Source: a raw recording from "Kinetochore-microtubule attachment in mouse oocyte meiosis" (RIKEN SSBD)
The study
The authors ask how the stability of attachments between kinetochores and spindle microtubules is regulated during meiosis I in mouse oocytes, looking at Aurora B/C kinases, the phosphatase PP2A-B56 and the stretching of paired chromosomes (bivalents).

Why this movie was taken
It is one of a set of oocytes expressing mNeonGreen-Nsl1, PP2A-B56ε-mNeonGreen or PP2A-B56ε-mNeonGreen-Nsl1. Nsl1 is a kinetochore protein, so fusing B56ε to it is a way to direct the phosphatase subunit to kinetochores; mNeonGreen-Nsl1 lacks B56ε. Which fusion this oocyte had is not recorded. Left panel: confocal fluorescence, a maximum projection of 17 planes 1.5 µm apart; green is the fusion, magenta is H2B-mCherry (chromosomes). Right panel: transmitted light, middle plane only. Each field is 30 µm wide (0.068 µm per pixel in the source). There are 150 frames, about 5 min apart, from 0 to 744.5 min; one is missing and black. The stage at the first frame is not recorded. Whole-field jumps are probably microscope re-centring. Images are smoothed, gamma 0.8, with fixed contrast per channel, so a weak channel may show mostly background. Bleaching is uncorrected. Projection hides depth. The recording was not selected for its content and may be uneventful.

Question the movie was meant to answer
Where is the green fusion over time, and how do the chromosomes behave and with what timing in an oocyte expressing it?

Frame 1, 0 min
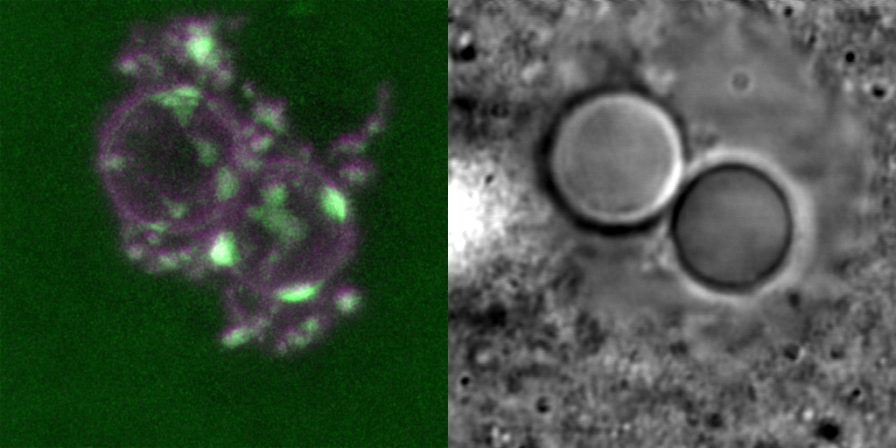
This is a mouse oocyte in prophase I, its germinal vesicle (the large oocyte nucleus) still intact. The smooth nucleoplasm stands out from granular cytoplasm and holds two nucleoli, each roughly 8-9 µm across. H2B-mCherry shows chromatin wrapped around both nucleoli, with clumps and strands nearby. This resembles the "surrounded nucleolus" arrangement, typical of fully grown, largely transcriptionally silent oocytes that can resume meiosis.

The fusion is concentrated in patches on the nucleolar surfaces and in neighbouring chromatin clumps, many overlapping H2B. They are too broad to be individual kinetochores, and are probably chromocentres, where pericentromeric heterochromatin from several chromosomes gathers. Nsl1 could be held there through HP1, which is linked in other cells to the Mis12 complex that contains Nsl1 (PMC4343280, PMC5101189), but this pattern does not tell us whether B56ε is attached. The diffuse signal is about a quarter brighter in the cytoplasm than in the nucleoplasm, so unbound fusion is probably mostly kept outside the nucleus, although autofluorescence could contribute.

Once Cdk1 is activated, the nuclear envelope normally breaks down, bivalents condense, and microtubules form a spindle that captures and stretches them. Aurora B/C destabilises kinetochore attachments, while PP2A-B56 opposes it, favouring stability. If this fusion carries B56ε, the experiment tests whether bringing phosphatase to kinetochores changes attachment, and hence chromosome alignment and anaphase timing. None of that has begun: there are no separate bivalents and no spindle.

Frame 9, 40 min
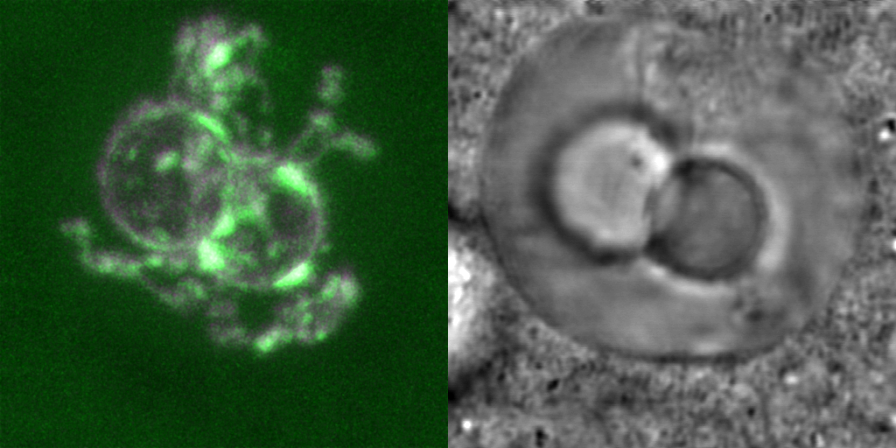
The oocyte is still in prophase I, but its nucleus now looks to be preparing for envelope breakdown. Chromatin beyond the nucleoli has drawn out into clearer, thicker H2B-labelled threads, consistent with early condensation, though individual bivalents cannot be told apart.

The fusion changes abruptly. It stays mostly in the presumed chromocentres through 25 min, then by 35 min also lines the nucleolar rims, and by 40 min much of the threadlike chromatin. The original patches stay bright, so this looks like extra protein binding chromatin, rather than release from the old sites. The nucleoplasm itself fills at the same time, from about 0.8 times the cytoplasmic level at 0 min to 0.9 at 25 min and 1.1 at 40 min, so the fusion is entering the nucleus before the envelope visibly fails. Import driven by rising Cdk1 activity is a plausible cause, but the movie does not report Cdk1.

The nucleoli move closer and overlap at 40 min, when one looks less round, with small dark inclusions. That could be early nucleolar disassembly or fusion, or just overlap out of focus. The smooth outline of the germinal vesicle, about 25 µm across, shows no sign of breakdown.

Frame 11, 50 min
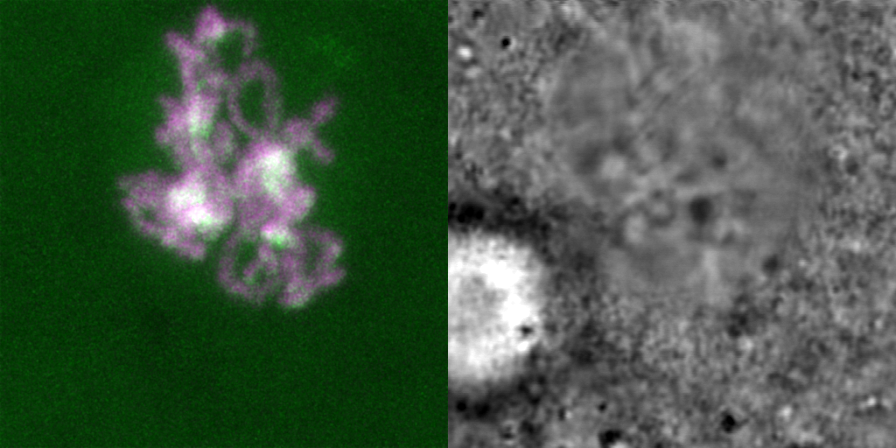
The oocyte has undergone germinal vesicle breakdown and entered prometaphase I. At 45 min the envelope is still partly visible but fading and irregular, while both nucleoli have shrunk and turned granular. By 50 min the outline and nucleoli are gone, leaving small remnants in a smoother zone that organelles have not yet filled. The two nucleoli were still distinct at 45 min, so the change at 40 min was probably early disassembly, not fusion. Cdk1 phosphorylation of lamins and nuclear pore proteins normally drives this collapse.

The chromatin draws inward and thickens, its H2B signal brightening as it condenses. Several open loops probably are bivalents, whose homologues are joined by chiasmata.

The fusion floods the nuclear space just before that space is lost: at 45 min its diffuse signal fills the germinal vesicle out to its border, about a third brighter than the cytoplasm, and by 50 min this has begun to even out. Entry from the cytoplasm and release from chromatin could both supply it, because the signal bound along the threads falls by nearly half over the same step. The loss is not complete. At 50 min the contracting chromatin again carries fusion along much of its length, brightest in a few blurred clusters, probably grouped pericentromeres, not yet resolvable as kinetochores. No spindle is discernible.

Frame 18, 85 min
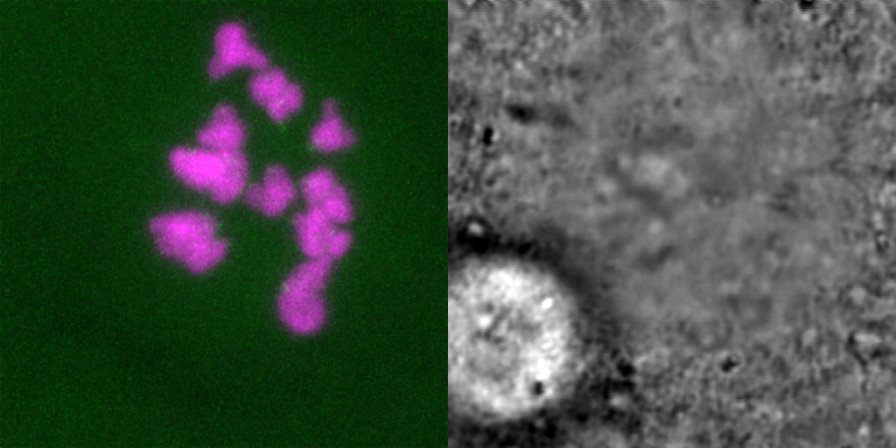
The oocyte is finishing condensation and resolving its bivalents into separate bodies. Up to 60 min H2B still marks open loops between chiasmata; by 70-75 min these have mostly closed into thick, compact blocks, probably through condensin. The chromosome mass first shortens from about 20 to 18 µm, then spreads back to about 20 µm by 85 min, opening gaps around a largely chromosome-free centre. Fewer than the 20 expected bodies are distinct, so some bivalents still touch or overlap. In other mouse oocytes, a growing microtubule ball pushes chromosomes outward at this stage; that is a likely cause here, though no spindle can be discerned.

Most of the fusion leaves the chromatin and its pericentromeric clusters between 50 and 60 min, with the largest fall by 55 min, too abruptly for bleaching. Loss of HP1 binding is one possibility. What stays behind resolves from 60 min into small discrete puncta, about 25 to 28 of them on the chromosomes at 65-80 min and very few elsewhere. Their size and number fit kinetochores, some still grouped or too dim to resolve, so the fusion probably moves from pericentromeric chromatin to kinetochores as prometaphase begins. This does not identify the construct, because either Nsl1 fusion should do it.

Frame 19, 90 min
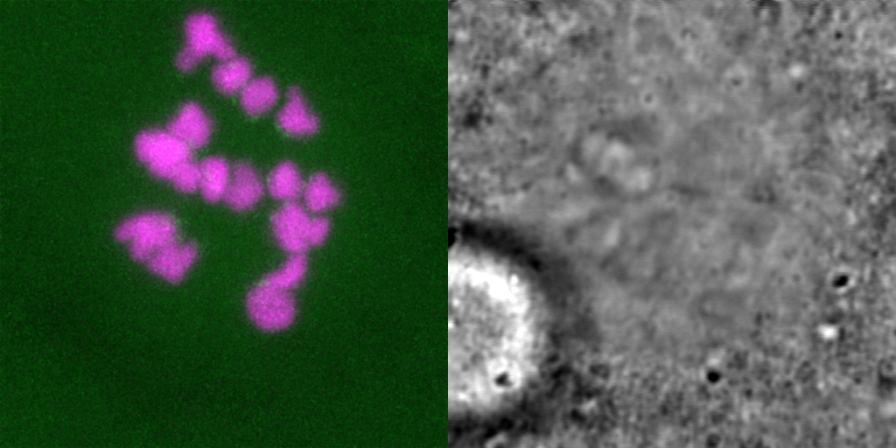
The bivalents are still separating from one another as the oocyte continues through early prometaphase I. A lobed body near one end of the group now appears as two rounded ones, and the central mass and neighbouring column also resolve into more pieces, leaving roughly 15-18 distinguishable bodies. Since homologues should still be held by chiasmata, this is probably touching or overlapping bivalents moving apart or rotating, not anaphase. The group widens slightly, from about 14 to 15 µm, while its length stays near 21 µm. That modest spread fits outward pushing by growing microtubules, but no spindle is visible, and the chromosomes are not yet aligned.

Discrete fusion puncta continue to mark the chromosomes, several facing the central gap, which supports kinetochore loading, although most chromosomes still lack a clear pair. The diffuse fusion is about a fifth brighter in the smooth zone around the chromosomes than in the cytoplasm beyond it. Exclusion of organelles from that zone could account for this without any binding to microtubules. The construct remains unidentified.

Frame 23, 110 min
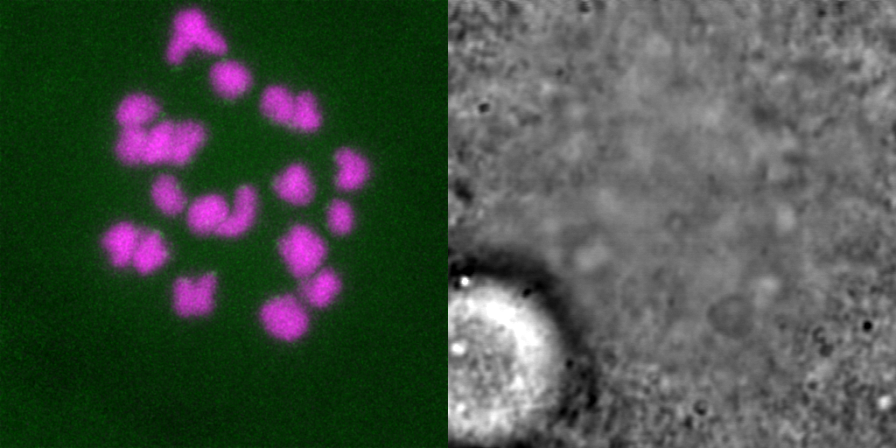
The oocyte continues early prometaphase I, pushing its bivalents apart until roughly 20 bodies can be counted, the full mouse set, although a few still overlap. Touching neighbours separate early on one flank, by 95 min, and a three-body clump on the other releases one member between 95 and 105 min. The group widens from about 15 to 18 µm but lengthens only slightly, to about 22 µm. Steady spreading around open space supports outward pushing by a growing microtubule mass, although no spindle outline, alignment or congression is visible.

As bivalents come free, their shapes become readable: one is a hook, another a block with two horns pointing inward. Mouse chromosomes are telocentric, so the horns may be the centromeric ends of the two homologues. Fusion puncta sit at a horn tip and along other inward-facing edges, and about 33 can now be counted, most at chromosome edges and almost none away from chromosomes. A full set would give about 40, because the paired sister kinetochores of each homologue act as one unit in mouse meiosis I (PMC4823989). Kinetochore loading is therefore likely across most bivalents. In other mouse oocytes, kinetochores likewise face the early spindle while arms point outward. This location does not distinguish the constructs.

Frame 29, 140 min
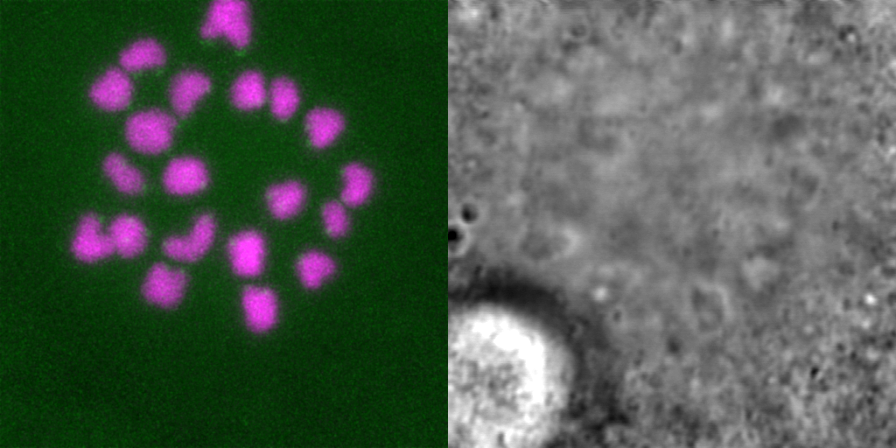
The oocyte finishes disentangling its bivalents and spreads them into a loose ring, still in prometaphase I about 90 min after envelope breakdown. H2B now marks 20 distinct bodies, the full mouse set of bivalents, and because the same 20 can be traced back to 110 min, no homologues have parted. The four-body cluster on one flank loosens first at 125 min and has separated by about 135 min. The crescent-shaped bivalent slides past its round neighbour, overlapping it most at 125 min, and is clear of it by 140 min.

The group widens from about 18 to 20 µm without obvious lengthening, while its upper centre stays largely empty. That fits chromosomes riding on a growing microtubule ball, perhaps approaching the ring-like "prometaphase belt" known in mouse oocytes. The bivalents stay compact rather than stretched along a shared axis, so bioriented tension is not evident.

Fusion puncta remain dim but are now widespread: about 33-35 mark chromosomes at 125-140 min, four in five of them at chromosome edges, including the inward-pointing tips of the V-shaped bivalent, where centromeres probably lie. Kinetochore loading is well supported, although the construct stays unidentified.

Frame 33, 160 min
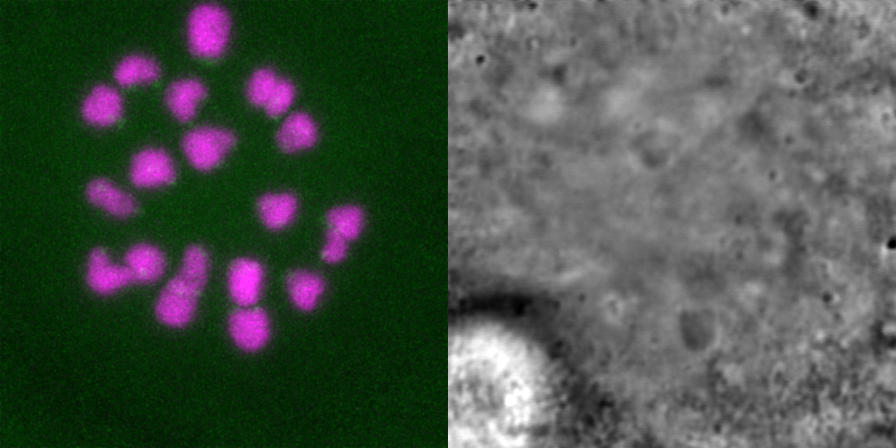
The oocyte remains in prometaphase I, but its bivalents now rearrange individually rather than spreading outward together. Two neighbours in one flank of the ring draw close by about 150 min and pass one another: one shifts about 4-5 µm inward relative to most of the group, while the other slides outward. Most other bivalents keep their order, so this is not rotation of the whole ring. Motors or lateral microtubule contacts probably carry these two, although projection hides any movement in depth.

The group narrows only slightly, from about 20 to 19 µm, suggesting that the earlier expansion has stalled. All 20 bivalents can still be followed. The two-horned bivalent becomes oval by 160 min, probably by turning, and the V-shaped one straightens and overlaps its round neighbour. Neither change shows biorientation, because no common spindle axis or plate has emerged.

Fusion puncta mark many chromosome tips and facing edges, including the inward tip of the bivalent that moved inward. Most bivalents now carry at least one, so kinetochores are probably loaded well before the bivalents come under visible tension.

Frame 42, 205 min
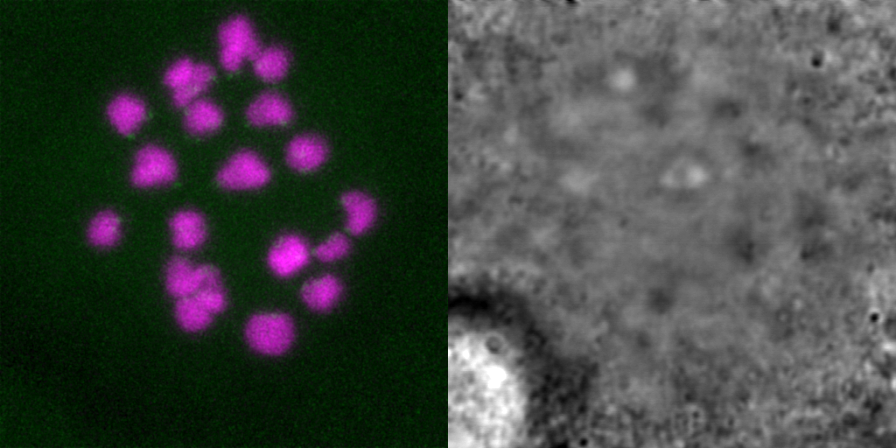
The oocyte stays in prometaphase I, still shuffling individual bivalents rather than aligning them, about 155 min after envelope breakdown. The overlapping pair in the upper flank separates by 175-180 min: one member joins the bivalent at the end of the group, while the other stays deeper and meets two neighbours that have drawn together. On the opposite side of the group, the V-shaped bivalent leaves the rim and packs against two others by 200 min. A small bivalent also detaches from its flank partner and moves inward.

The group keeps about the same size, 19-20 by 23 µm, and all 20 bivalents can still be accounted for. Local exchange within a stable envelope suggests transient, probably mostly lateral, microtubule contacts. One central bivalent becomes broader and more triangular by 200-205 min; this could be early stretching or simply rotation. No shared axis, plate or spindle outline supports biorientation.

Fusion puncta lie at bivalent tips and between neighbours, about 37 to 42 by 185-200 min. That matches the roughly 40 kinetochore units expected from 20 bivalents, so the fusion is very probably on most kinetochores, although dim ones can be missed and overlapping ones merge. The puncta sharpen as the diffuse signal begins to fade.

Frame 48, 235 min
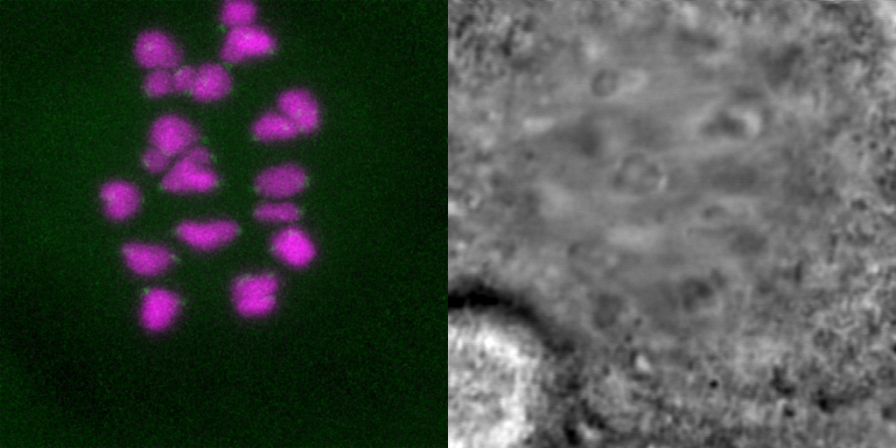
The oocyte is beginning to biorient its bivalents, about three hours after envelope breakdown. From about 215 min several lengthen along one shared axis: the triangular central bivalent keeps its broad shape, making early stretching likelier than rotation, while a lower one draws out to about 4 µm by 220 min and stays flat. Fusion puncta, still about 40 in all, now sit at opposite ends of several stretched bivalents, as expected if the homologues' kinetochores are pulled toward opposite poles. This ties the puncta to the sites of force, and so to kinetochores, but does not identify the construct.

The group narrows along this axis from about 19 to 15 µm, with little change across it, so congression has started. Fine transmitted-light streaks along the same axis probably reflect a bipolarising spindle. A small flank bivalent elongates at 210 min and by 220 min may be two linked lobes; overlap prevents calling separation.

Other bivalents remain round or clustered, and staggered positions mean no metaphase plate yet. Attachments are probably still being corrected.

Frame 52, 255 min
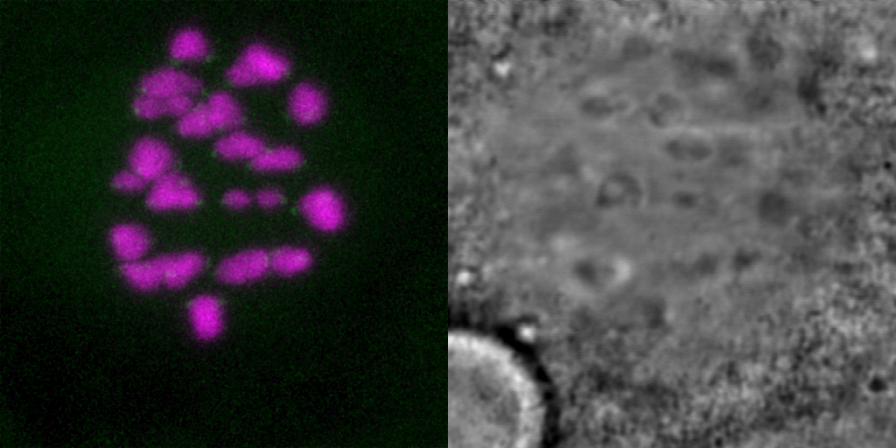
The oocyte is still in prometaphase I and now pulls strongly on a few bivalents while others keep being repositioned. The small flank bivalent becomes a clear dumbbell: its lobes are about 1.9 µm apart centre to centre at 245 min, closer to 1.6 µm at 250 min, then about 2.2 µm with a dim gap. This back-and-forth, with fusion puncta at some outer ends, suggests homologues pulled toward opposite poles but probably still joined by a chiasma. A premature split cannot be excluded.

Two flattened bivalents move from the flank toward the spindle midzone between 245 and 255 min, both aligned with the presumed spindle axis. A bright, round one instead moves poleward, so attachment there may be unbalanced. The group stays about 15-16 µm wide, so the earlier narrowing has stalled short of a plate.

The notched block opposite resolves into two bodies by 245 min, more likely overlapping bivalents than separating homologues. Fusion puncta remain too faint to identify the construct.

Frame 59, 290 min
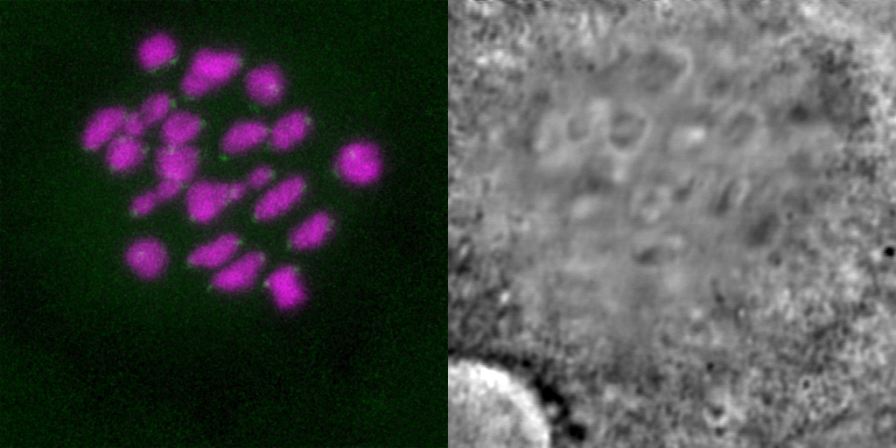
The oocyte has turned its forming spindle as a unit while more of its bivalents come under bipolar pull. The bivalents' long axes swing gradually by about 25-30°, and the whole group turns with them, so they are probably held in one shared microtubule framework.

The small dumbbell's lobes reach about 3 µm apart at 265 min, then return to about 2 µm and stay paired. That recoil makes a surviving chiasma likelier than premature separation. Two more small dumbbells now emerge on the opposite side. Counting each dumbbell as one, 20 bivalents remain.

Two elongated bivalents pull clear of a round neighbour and align with the axis, with fusion puncta at opposite ends, as expected for bioriented kinetochores. The round one stays poleward, and the bright one opposite moves about 2 µm farther out, so the group lengthens along the spindle from about 16 to 18-19 µm. Four hours after envelope breakdown the bivalents are therefore spreading rather than closing on a plate, and tension has come before alignment. Premature attachment stabilisation by B56ε could do this, but the construct remains unidentified.

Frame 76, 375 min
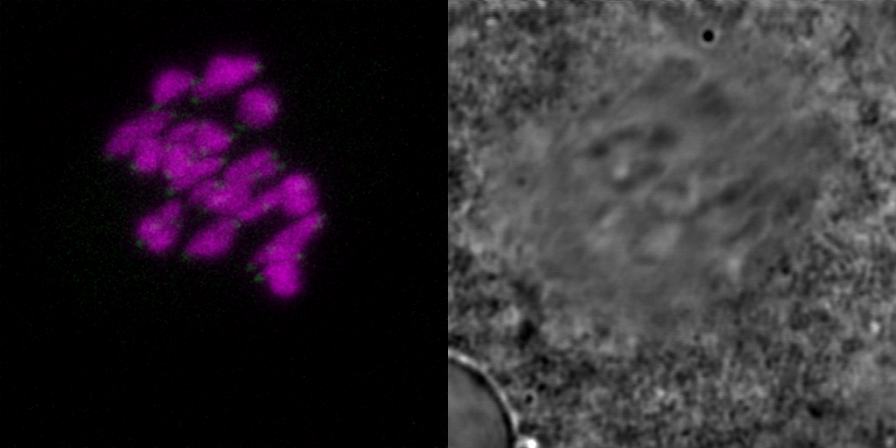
The oocyte is now congressing its bivalents, gathering them from a scattered array into a broad, uneven band across the spindle, nearly 5.5 hours after envelope breakdown. Along the spindle axis, the outermost bivalents close from about 15 to 10 µm. The bright poleward one lags through 330 min, then moves roughly 3 µm inward, reaching the band by 360 min. Opposite it, the other round one shifts inward and becomes pear-shaped from 345 min, probably stretching, though overlap could contribute. Both probably gained a connection to the far pole or were carried by motors, so their attachments had not been locked in place.

Most bivalents lie parallel to streaks in the organelle-poor spindle zone. Fusion puncta stand out better at their opposite ends as diffuse signal fades, which could reflect bleaching, protein loss or recruitment. The small dumbbell's lobes part and close again, supporting a surviving chiasma. Overlap now prevents a full count; the plate remains incomplete, with no anaphase, and the construct is still unidentified.

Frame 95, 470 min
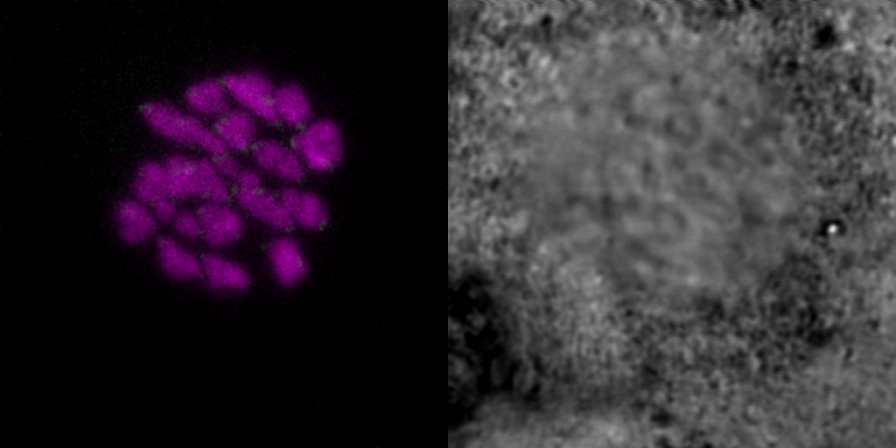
The oocyte fails to tighten its band into a metaphase plate, and instead the spindle appears to turn, about 7 hours after envelope breakdown. Through 405 min the bivalents form neat parallel rows, many drawn out with fusion puncta at opposite ends, which supports biorientation. By 440-455 min the band has loosened, spreading along the presumed spindle axis from about 10 to 14 µm. One bivalent at its edge separates from its neighbour and lies about 3 µm farther poleward, although it carries puncta on both sides, so its pull may be unbalanced.

The shared long axis then swings by roughly 60°, mostly after 440 min. By 470 min many bivalents look shorter and rounder, the group is almost circular, and the transmitted-light streaks give way to a mesh. This probably reflects a spindle also tilting in depth, or the oocyte rolling, rather than sudden loss of tension; dimmer H2B and fusion signals could come from greater depth. Overlap and tilt now obscure alignment, but no two separating chromosome sets appear, so there is no anaphase.

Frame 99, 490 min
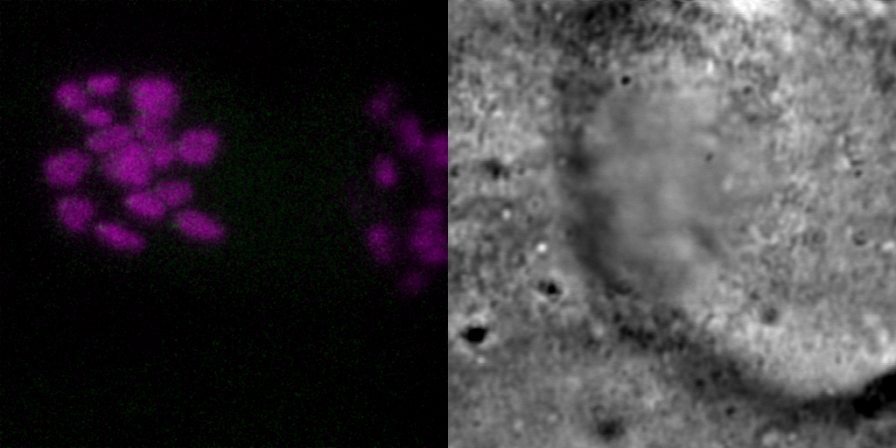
The oocyte enters anaphase I between 475 and 480 min, a little over 7 hours after envelope breakdown. At 475 min the bivalents look long and parallel again, supporting my earlier view that the 470 min rounding was spindle tilt, not lost tension. By 480 min they have parted into two sets about 12 µm apart, reaching roughly 17 µm by 485 min and at least 19 µm by 490 min, when one set lies partly outside the field. APC/C activation presumably let separase cut arm cohesin, releasing chiasmata.

The homologues separate from a broad band, so a tight plate was not needed for anaphase. Some fusion puncta lead at poleward tips, as kinetochores should. Two bodies trail one set at 485 min but have drawn closer to it by 490 min, with no persistent bridge visible.

One set lies inside a rounded bulge bordered by the cell edge at 485 min, probably the start of polar body extrusion. A curved boundary at 490 min may be a furrow, but completed division is not shown. The construct remains unidentified.

